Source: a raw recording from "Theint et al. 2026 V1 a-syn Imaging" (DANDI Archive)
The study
Lewy body dementias involve alpha-synuclein aggregates in cortical neurons and impaired visual perception. The authors inject mouse primary visual cortex (V1) with alpha-synuclein pre-formed fibrils, which seed aggregates, or a control solution, and image neuronal activity through a cranial window over the following months.

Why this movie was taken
It is one of many recordings, of spontaneous activity or of responses to drifting gratings, and was not chosen for what it shows; it may be uneventful. Awake, head-fixed Thy1-jRGECO1a mouse 432 faces a black screen 5 months after injection, with no visual stimulus; the file does not say which injection it had. Two-photon imaging, one plane 200 µm deep in V1. jRGECO1a brightens when neurons and their processes fire; it does not report aggregates. Left: fluorescence, fixed contrast. Right: dF/F of the same field against each pixel's 30th percentile in this clip, black 0% to white +60%; faint flickering grain is photon noise. The clip is 59.6 s of a longer recording: 150 frames, about 0.4 s apart, each averaging 4 raw frames (10 Hz), so fast events are blurred. Frames are rigidly aligned and smoothed; motion in depth remains and bleaching is uncorrected. Pixels 1.1 µm; view may be rotated or mirrored.

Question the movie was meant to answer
What spontaneous activity, if any, occurs in this field, where and when?

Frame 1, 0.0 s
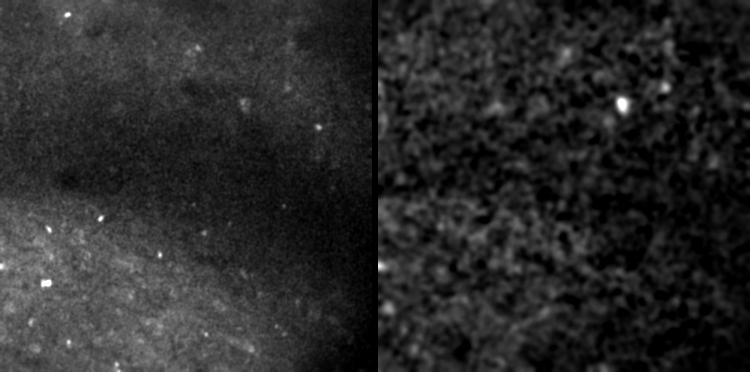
This is layer 2/3 of mouse visual cortex, where Thy1-driven jRGECO1a labels mainly excitatory pyramidal neurons, with their cell bodies set in a neuropil of dendrites and axons. When a neuron fires, calcium enters through voltage-gated channels, binds the sensor and brightens it. In Thy1-jRGECO1a mice the signal halves in only 0.11–0.18 s after visual responses [PMC6181368], so a brief burst should occupy just one or two of these 0.4 s frames. With a black screen and no stimulus, activity should come from recurrent cortical, thalamic and arousal-related input. The recording asks which cells fire spontaneously; it cannot show aggregates, and the injection this mouse received is unknown.

As the clip opens, one neuron at the upper edge of the dark band is already active: its soma is about 100% above baseline and matches a cell-like body in the fluorescence. A weaker spot lies nearby. The neuropil is also raised, by roughly 8–12% over its typical level in every part of the field, so diffuse input to dendrites and axons may accompany the single active cell. The dim band is probably the shadow of an overlying vessel, which would hide activity there. The small, very bright puncta mostly lack matching dF/F. They may be lysosomal sensor deposits, known in these mice [PMC6181368], or lipofuscin; several saturate the fluorescence scale, so small changes in them could not be seen.

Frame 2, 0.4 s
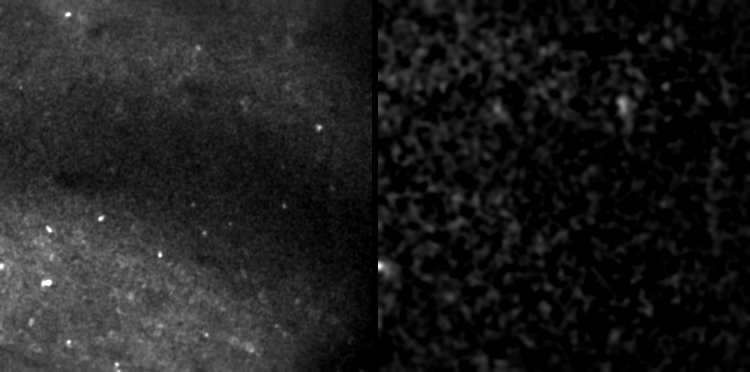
The active neuron's calcium is falling back toward rest. Its dF/F drops from about 100% to about 45% within one frame, and the matching cell body dims in the fluorescence. Loss of more than half the signal in about 0.4 s fits calcium being pumped out and unbinding from jRGECO1a after a brief burst, with no sign of sustained firing. The weaker neighbouring spot has also nearly gone.

The surrounding neuropil dims as well, by roughly 8–12% in the upper field, the dark band and the lower field alike. The diffuse rise in the opening frame was therefore brief. It could be the tail of shared input to many dendrites and axons; a small shift in depth could also dim the tissue broadly, and one step cannot separate them.

A spot at the left margin stays elevated, but it coincides with a bright punctum cut by the field edge, so residual motion is as likely as activity.

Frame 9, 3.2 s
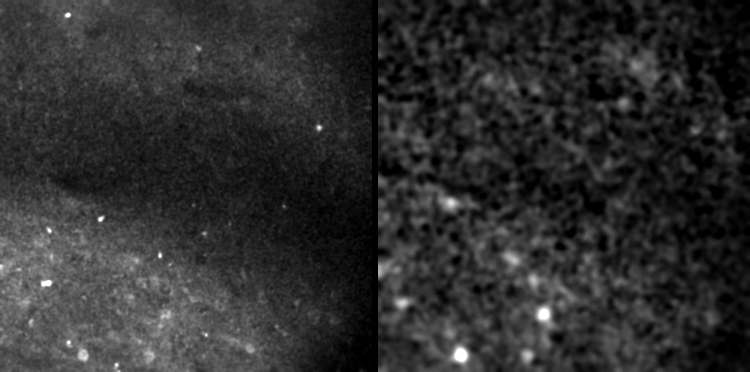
Several neurons in the lower part of the field brighten together, out of a lull. At 2.0–2.4 s the neuropil falls 4–8% below its typical level, while the neuron from the opening frame lights up again alone, to about 65%, so it bursts intermittently. At 2.8 s the neuropil and at least two lower cell bodies begin to rise. By 3.2 s seven soma-sized sites are active at once: a lower soma at about 75%, another near the lower-left edge that jumps from baseline to about 100% in one frame, one beside the lower border of the dark band, and weaker ones between them. Some match pale rings in the fluorescence, as expected of a cytosolic sensor excluded from the nucleus. Neuropil also rises 7–12% above its typical level across the field.

A shared recurrent or arousal-related input could recruit the cells and neuropil together. The vessel shadows and other fixed structure match the rest of the clip about as well as in ordinary frames, so a jump of the focal plane large enough to create seven cells is unlikely, though a slight shift in depth cannot be ruled out.

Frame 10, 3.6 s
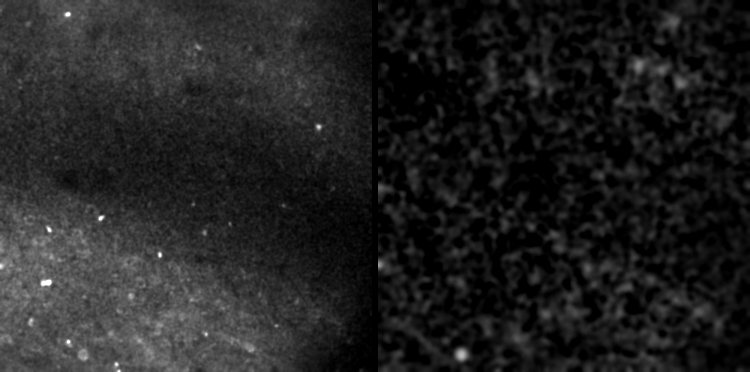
The group activation ends within one frame, as the neurons clear their calcium. The lower soma falls from about 75% to 20%, the soma near the lower-left edge from about 100% to 50% and then 20% by 4.0 s, and the weaker sites vanish with them. In Thy1-jRGECO1a mice the signal halves in 0.11–0.18 s after visual responses [PMC6181368], so losing most of it in a 0.4 s frame is what the end of a brief burst should look like and does not require defocus. The somata that brightened together therefore probably fired together.

The lower-left-edge soma keeps the clearest remnant and stays visible as a pale ring, probably because its burst was larger or lasted slightly longer. The neuropil falls with the cells, by roughly 5–11% across the field, so whatever input reached it was also short. Faint spots in the upper right are too weak to call activity.

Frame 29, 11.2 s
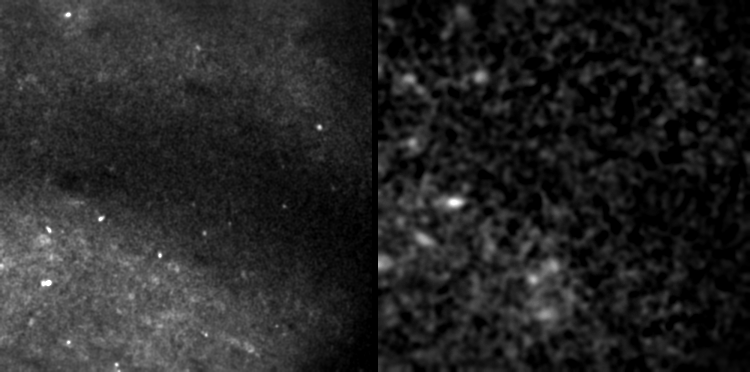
Between 3.6 and 11.2 s single neurons fire one after another, and a group in the lower left then begins to rise. The soma near the lower-left edge is at rest by 4.8 s, when the lower soma from 3.2 s shows a weaker event and, just before, an upper-left site is up. A lower-edge site is active at 5.6–6.0 s and again near 6.8 s. The opening-frame neuron at the upper edge of the dark band fires again at 6.8 and 8.4 s, reaching about 65% and 85%; with 0.0 and 2.4 s this is repeated bursting by one cell. At 10.4 s an upper-left neuron gives the strongest event of the interval, about 100%, then fades over three frames, as expected of calcium clearance.

At 11.2 s several sites brighten together on the left and lower side, with a diffuse patch of lower neuropil. The strongest lies beside the lower border of the dark band, a site that was already up at 10.4 s and took part in the 3.2 s event; the lower soma and its neighbour are rising too. The same neighbourhood being recruited again suggests a shared recurrent or arousal-related input. A small movement in depth cannot be excluded, but nothing in the fixed structure calls for one.

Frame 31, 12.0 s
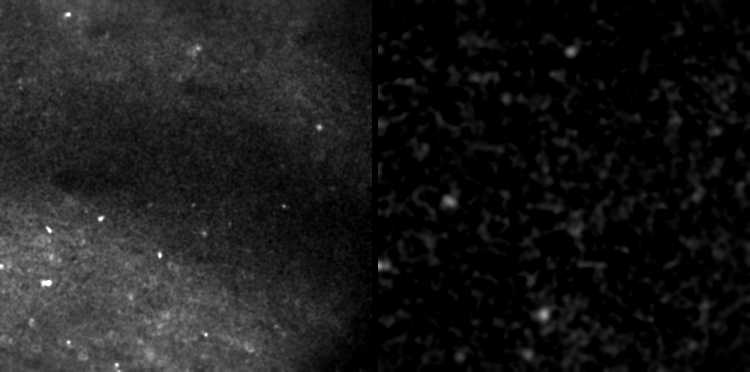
Four neurons in the lower field fire together and then clear their calcium. At 11.6 s the lower soma and its upper neighbour, both rising at 11.2 s, reach about 90% and 70%, the site beside the lower border of the dark band reaches about 95%, and the soma near the lower-left edge jumps from baseline to nearly 80%. Pale bodies match them in the fluorescence. All four were also up at 3.2 s, so this looks like the same local group recruited a second time, possibly by shared recurrent input.

By 12.0 s the upper neighbour and lower-left-edge soma have fallen to about 15–20%, while the lower soma and the border site keep remnants of 35–40% that shrink further at 12.4 s. A fall to a fifth or two-fifths in one frame fits clearance from the fast Thy1-jRGECO1a signal after a brief burst. The neuropil dims with the cells across the field, so the shared event lasted no more than about a second. A spot in the upper field at 12.0 s is too weak to interpret.

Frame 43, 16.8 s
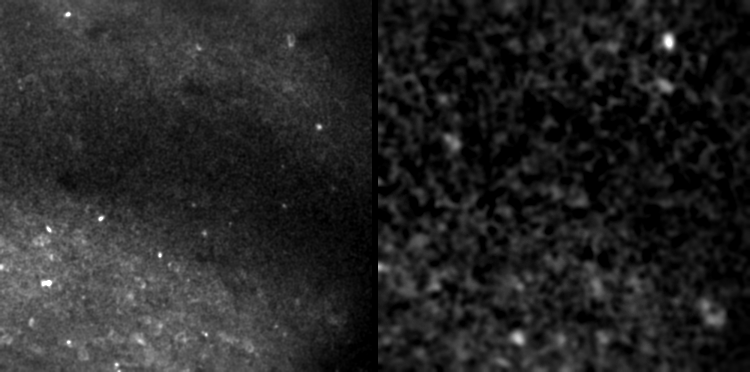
After about four seconds of sparse, mostly weak activity, one neuron in the upper right fires strongly and the lower neuropil brightens diffusely. Between 12.8 and 16.0 s the cells from the previous event stay near baseline, and only isolated sites rise, a different set at each time, so that burst did not set off sustained firing. Among them, the opening-frame neuron gives a modest event at 14.8 s and a lower-edge site one at 16.0 s.

The upper-right cell is the clearest candidate: its dF/F jumps from baseline to about 80% in one frame, and a bright ring around a dark centre appears in the fluorescence, as expected when calcium lights cytosolic jRGECO1a around the nucleus. It was faintly elevated at 13.2–13.6 s, so it may fire intermittently. It lies well above the dark band and is a different cell from the opening-frame neuron. A site in the dark band is also up at both 15.2 and 16.8 s, but not at 16.0 s.

A soma near the lower edge reaches about 50% with the diffuse rise, and weaker sites appear at the lower right. The neuropil is only about 4% above its typical level, so any shared recurrent or arousal-related input was mild.

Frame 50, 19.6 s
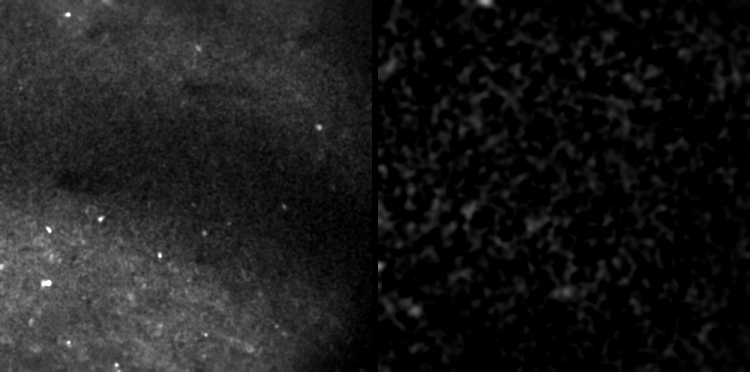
The lower-edge neuron fires a train of bursts after its neighbours have quieted, and the field then settles into a lull. The upper-right cell falls from about 80% to 25% by 17.2 s and to rest by 17.6 s, an ordinary clearance for Thy1-jRGECO1a. The lower-edge soma goes up and down: about 50% at 16.8 s, 30% at 17.2 s, 65% at 17.6 s, 25% at 18.0 s and 50% again at 18.4 s, before fading by 18.8 s. These repeated rises while the upper-right cell is silent favour bursts of its own over one shared input.

A lower-left site peaks at about 55% at 18.4 s, then stays faintly raised through 19.6 s, consistent with slow calcium decay or occasional spikes. The left-margin flash at 18.0–18.4 s lies at the edge and could be motion.

By 19.6 s neuropil dF/F is low, so the diffuse rise at 16.8 s did not persist. A spot at the top edge is too close to the border to interpret.

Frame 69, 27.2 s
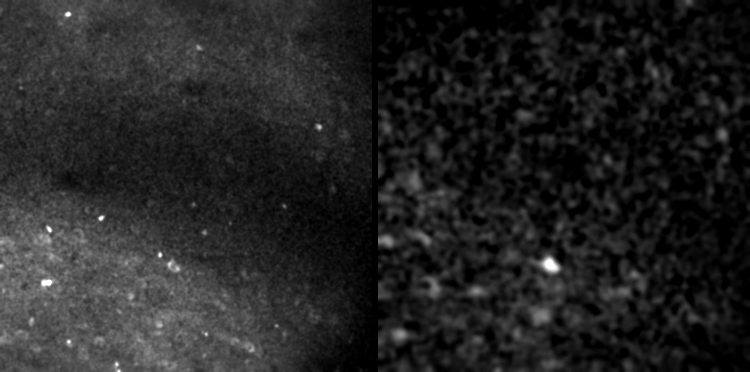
Single neurons fire around a brief field-wide trough, and then one neuron in the lower neuropil fires strongly. A lower-left site rises again at 20.0 s. At 20.8 s fluorescence drops 10–12% below its typical level everywhere, even within the dark band, and largely recovers by 21.6 s, a brief withdrawal of diffuse neuropil signal that could reflect reduced shared input or an optical change. A lower-edge neuron fires out of this trough at 21.2 s, reaching about 70% and falling to 30% in the next frame, and two other lower-edge cells follow at 21.6–22.0 s, so the local network was not silenced.

A diffuse brightening at 23.2–23.6 s brings little beyond a modest event in the opening-frame neuron. The fixed structure matches the rest of the clip unusually poorly at 23.6 s, so tissue motion probably contributes here.

At 27.2 s a neuron in the lower neuropil jumps to nearly 80% and shows as a bright ring beside a punctum, as expected of calcium-bound jRGECO1a around a nucleus. Its weaker neighbours are less certain.

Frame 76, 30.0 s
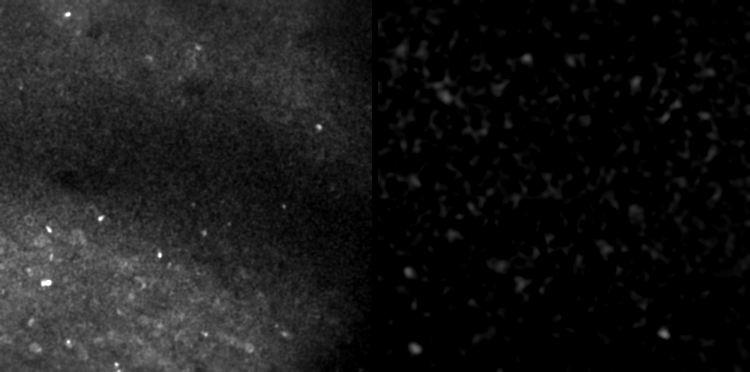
The neuron in the lower neuropil sustains its activity and a neighbour joins it, activity then moves to other cells, and the field drops into a brief trough. At 27.6 s the first cell is still above 70%, and the soma below it climbs to about 60%. That soma is the lower cell that fired at 3.2 and 11.6 s, so it is recruited repeatedly. Both keep only remnants at 28.0 s, as expected of calcium clearance.

A soma near the lower-left edge then fires: about 50% at 28.0 s, nearly 100% at 28.4 s and 50% at 28.8 s, a rise and fall over about a second that fits a short train of spikes. Upper-right sites are up at 28.8–29.2 s, and two upper-left sites at 29.6 s, which fade by 30.0 s.

At 30.0 s fluorescence falls to 6–8% below its typical level everywhere within one frame, even in the dark band. This is slightly shallower than the trough at 20.8 s, and the pattern of somata and vessels is unchanged. A brief drop in shared neuropil input and an optical change both remain possible; weak lower-left and lower-right signals persist through it.

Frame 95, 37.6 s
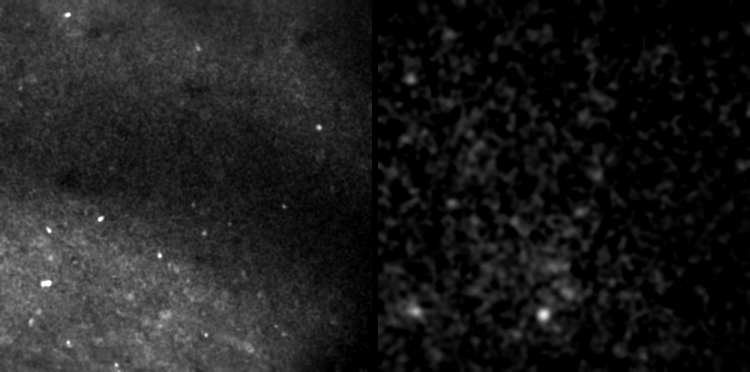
The network stays low for most of these seven seconds, with isolated cells firing, and then a lower neuron fires again. Weak to moderate events appear at 30.4 s in the upper left and at the lower edge, and a right-hand cell in the upper field reaches about 70% at 31.6–32.0 s. Fluorescence is 7–10% below its typical level at 32.8 s. The diffuse rise at 33.6 s only brings it back to about typical, with no clear group of somata, so it is a recovery of neuropil signal more than an event.

At 36.4 s three cells in the upper field and along the dark band brighten with another mild diffuse rise. All three have faded by 37.6 s, as expected of brief bursts. By then the lower soma that fired at 3.2, 11.6 and 27.6 s is at about 60% and matches a pale body in the fluorescence, and a lower-left site reaches about 40% with nearby neuropil. Local recurrent input could link them. The wider active set changes from moment to moment, but this soma keeps returning.

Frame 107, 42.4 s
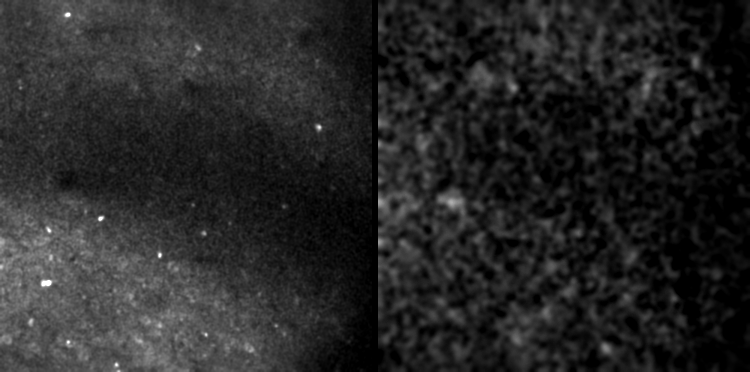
A group in the lower field fires together once more, and single neurons then take turns. At 38.0 s the lower soma peaks at about 90% with a second lower soma near 50%, weaker neighbours and neuropil up to 8% above typical; the lower soma and two of the weaker sites also rose at 3.2 and 11.6 s. By 38.4 s the lower soma is down to about 25%, a normal clearance. A cell at the lower-left margin is bright at 38.4 s and fades over about a second, though the field edge cuts it.

A lower-edge soma and an upper-right cell rise at 38.8 s and stay near 60% at 39.2 s. At 40.0 s a weaker signal returns in the cell that fired at 27.2 s. At 40.4 s the upper-right cell fires again, above 100%, together with an upper-field neuron above the dark band, which reaches about 130% at 40.8 s and then falls to 50% and 25%. Two events 1.6 s apart make the upper-right cell a repeated burster; it sits close to, but apart from, the one that fired at 16.8 s.

A trough follows at 41.6 s. At 42.0 s a lower-edge neuron fires, and at 42.4 s the neuropil is raised about 5% across the field. Its sharpest patch, beside the lower border of the dark band, is the site active at 11.2–11.6 s, so a weak event in that cell is likely.

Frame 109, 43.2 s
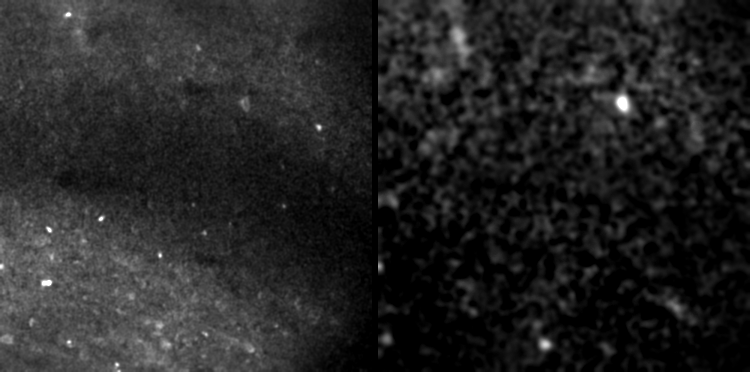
One neuron at the upper edge of the dark band fires strongly while most other cells stay quiet. It rises from about 25% at 42.8 s to over 110% at 43.2 s, and a ring around a dark centre appears with it, as expected of calcium-bound jRGECO1a outside the nucleus. It is the neuron that was active in the opening frame and again at 2.4, 6.8 and 8.4 s, so it keeps bursting through the clip. Neuropil rises about 8% in the upper field but not in the lower field, so any accompanying input is local to that side.

The patch beside the lower border of the dark band fades by 43.2 s. The repeatedly active lower soma gives a modest event at 42.8 s, about 40%, and a separate soma nearer the lower edge rises at 43.2 s. Both could be brief bursts. An upper-left streak, at a site that was also up at 30.4 s, may be an active process or an elongated cell.

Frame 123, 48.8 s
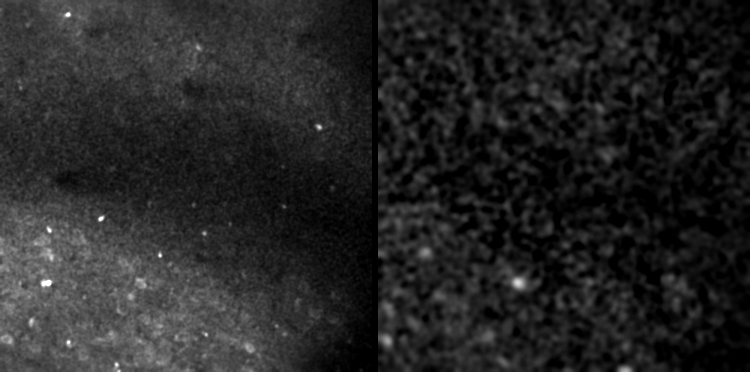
The neuron at the upper edge of the dark band bursts twice, and other single neurons fire around it. It stays near 100% at 43.6 s, then falls to 45% and 25% over the next two frames, a longer burst followed by calcium clearance. It rises again at 46.4 s, reaches over 110% at 46.8 s and steps down to 75%, 60% and 25% by 48.0 s, as expected of continued spikes that thin out.

Other sites take turns: at 44.0 s an upper-left cell that had also fired at 36.4 s, a lower soma at 45.2 s and another at 45.6–46.0 s, and lower-left sites at 46.8 s. At 47.2–47.6 s the soma near the lower-left edge that fired at 3.2 and 11.6 s is active again, at about 50%, and the cell from 27.2 s shows a weaker event.

The upper neuropil's diffuse rise at 45.2–46.0 s brings no matching group of active somata. The lower field's fixed structure matches the rest of the clip poorly at 45.6 s, so motion may contribute here. After a mild dip at 48.0 s, a lower neuron reaches about 50% at 48.8 s with a pale ring, a brief burst of its own.

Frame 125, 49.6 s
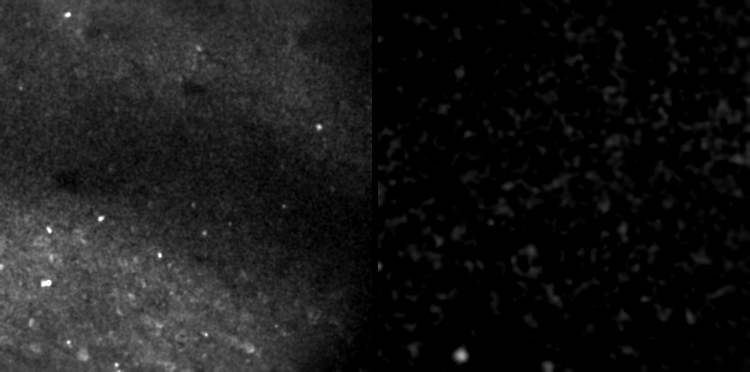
The lower neuron that rose at 48.8 s quiets over two frames, and the soma near the lower-left edge fires again as the rest of the field falls into a trough. The first cell keeps about half its signal at 49.2 s and is near background by 49.6 s. That stepwise fall fits calcium clearance after a brief burst.

The lower-left-edge soma is faintly raised at 49.2 s, then reaches about 50% against falling neuropil and matches a pale body in the fluorescence. It is the cell that fired at 3.2, 11.6 and 47.6 s, now firing without its former partners, so it can be active outside the group.

By 49.6 s fluorescence has dropped 7–8% below its typical level everywhere, including in the dark band. A fall this fast, shared by the whole field, could be a pause in diffuse input to the neuropil or an optical change; the pattern of vessels and somata gives no sign of a different plane.

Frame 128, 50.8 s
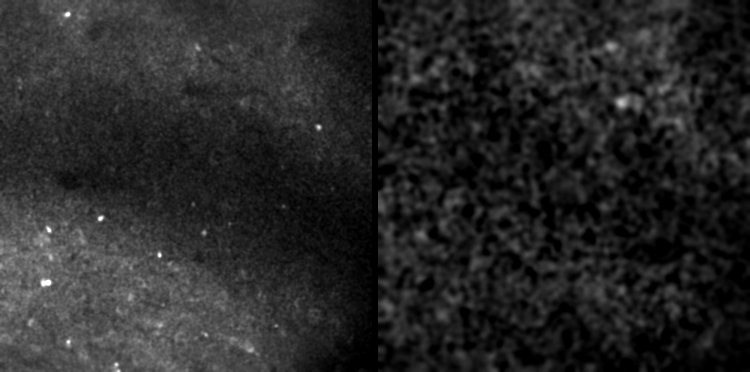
The neuropil signal reaches its floor and then recovers across the whole field, with only a few active cells. At 50.0 s the lower-left-edge soma is back at rest, a single-frame fall that fits a brief burst, and fluorescence sinks to 10–12% below its typical level everywhere.

At 50.4 s the signal climbs first in the lower and right neuropil. By 50.8 s the rise is field-wide, 8% above typical in the upper field and dark band and about 4% below them, and the neuron at the upper edge of the dark band, active at 43.2 and 46.8 s, brightens to about 50% in one frame. A weaker site above it is up in both frames, which modestly favours activity over noise.

A swing of nearly a fifth in under a second could be a pause and rebound in shared arousal-related or recurrent input to the neuropil. Such speed suits calcium better than a change in blood volume, which usually takes seconds. A small shift in depth is not excluded, but the vessels and fixed structure look the same before and after.

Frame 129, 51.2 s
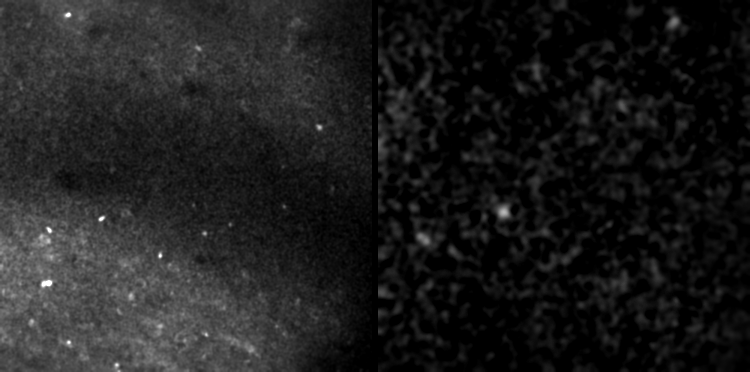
The field-wide recovery collapses within one frame while three separate neurons become the main active sites, so it did not become a sustained network event. Neuropil falls from 8% above its typical level to about 4% below in the upper field, and by less in the lower field. The neuron at the upper edge of the dark band drops from about 50% to 25%, as calcium clears, and the site above it is lost.

Against this falling background, a cell near the lower border of the dark band rises from background to about 60%. It lies well away from the neuron that fired at 27.2 s and is a newly active cell. A lower-left site, already faintly up, reaches about 30%, and the upper-right cell seen at 38.8 and 40.4 s shows a weak event. Local increases while the neuropil drops are best explained by sparse firing of individual cells.

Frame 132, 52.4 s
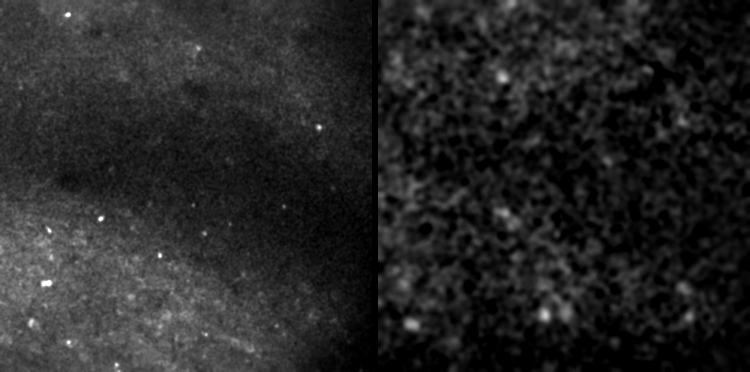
Neurons in the lower field take turns firing, and a diffuse rise in the upper field then follows without a shared burst. The lower-left cell, only modestly raised at 51.2 s, reaches about 90% at 51.6 s as its pale body brightens, as expected of calcium entry during a burst. It keeps about a quarter of that at 52.0 s and is lost by 52.4 s, an ordinary clearance.

At 51.6 s other lower sites brighten with it, one of them to nearly 50%, so a small group may share input. A different set follows. A lower-right soma peaks at 52.0 s and fades by 52.4 s, a soma near the lower-left edge stays up in both frames, and the lower soma that fired repeatedly earlier rises to about 50% at 52.4 s. The cell near the lower border of the dark band stays modestly raised throughout, consistent with continued spikes.

The upper neuropil is about 6% below its typical level at 52.0 s, then 8% above it at 52.4 s with one distinct soma-sized site. This brief rebound resembles the one at 50.8 s and again recruits few cells.

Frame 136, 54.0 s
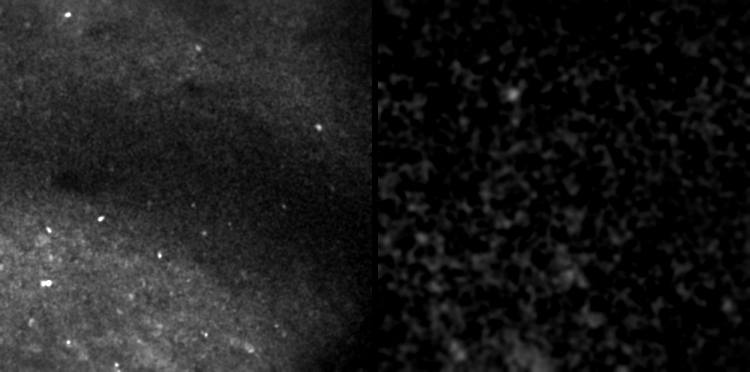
Two neighbouring neurons near the lower-left edge fire one after the other while the rest of the network quiets. The first keeps a weak remnant at 52.8 s as the second, just below it, starts to rise. This second soma goes from about 50% to 110% at 53.2 s, matching a brighter pale body in the fluorescence, then drops to 45% at 53.6 s and is lost by 54.0 s. That stepwise rise and fall fits calcium entry during a burst followed by clearance, and it repeats the course of this same cell's event at 28.4 s. Local excitation could link the pair, but one sequence cannot show it.

The lower soma active at 52.4 s is gone in one frame, as expected of a modest, brief event. A diffuse streak at the lower edge rises at 53.6 s and persists weakly, probably active neuropil or a process.

By 54.0 s the neuropil has eased back, most clearly in the upper field, to about 4% below its typical level. One upper-field site shows modest dF/F against this drop. It was already faintly up at 52.8 s and coincides with the cell that fired at 36.4 and 44.0 s, so it may be spiking weakly.

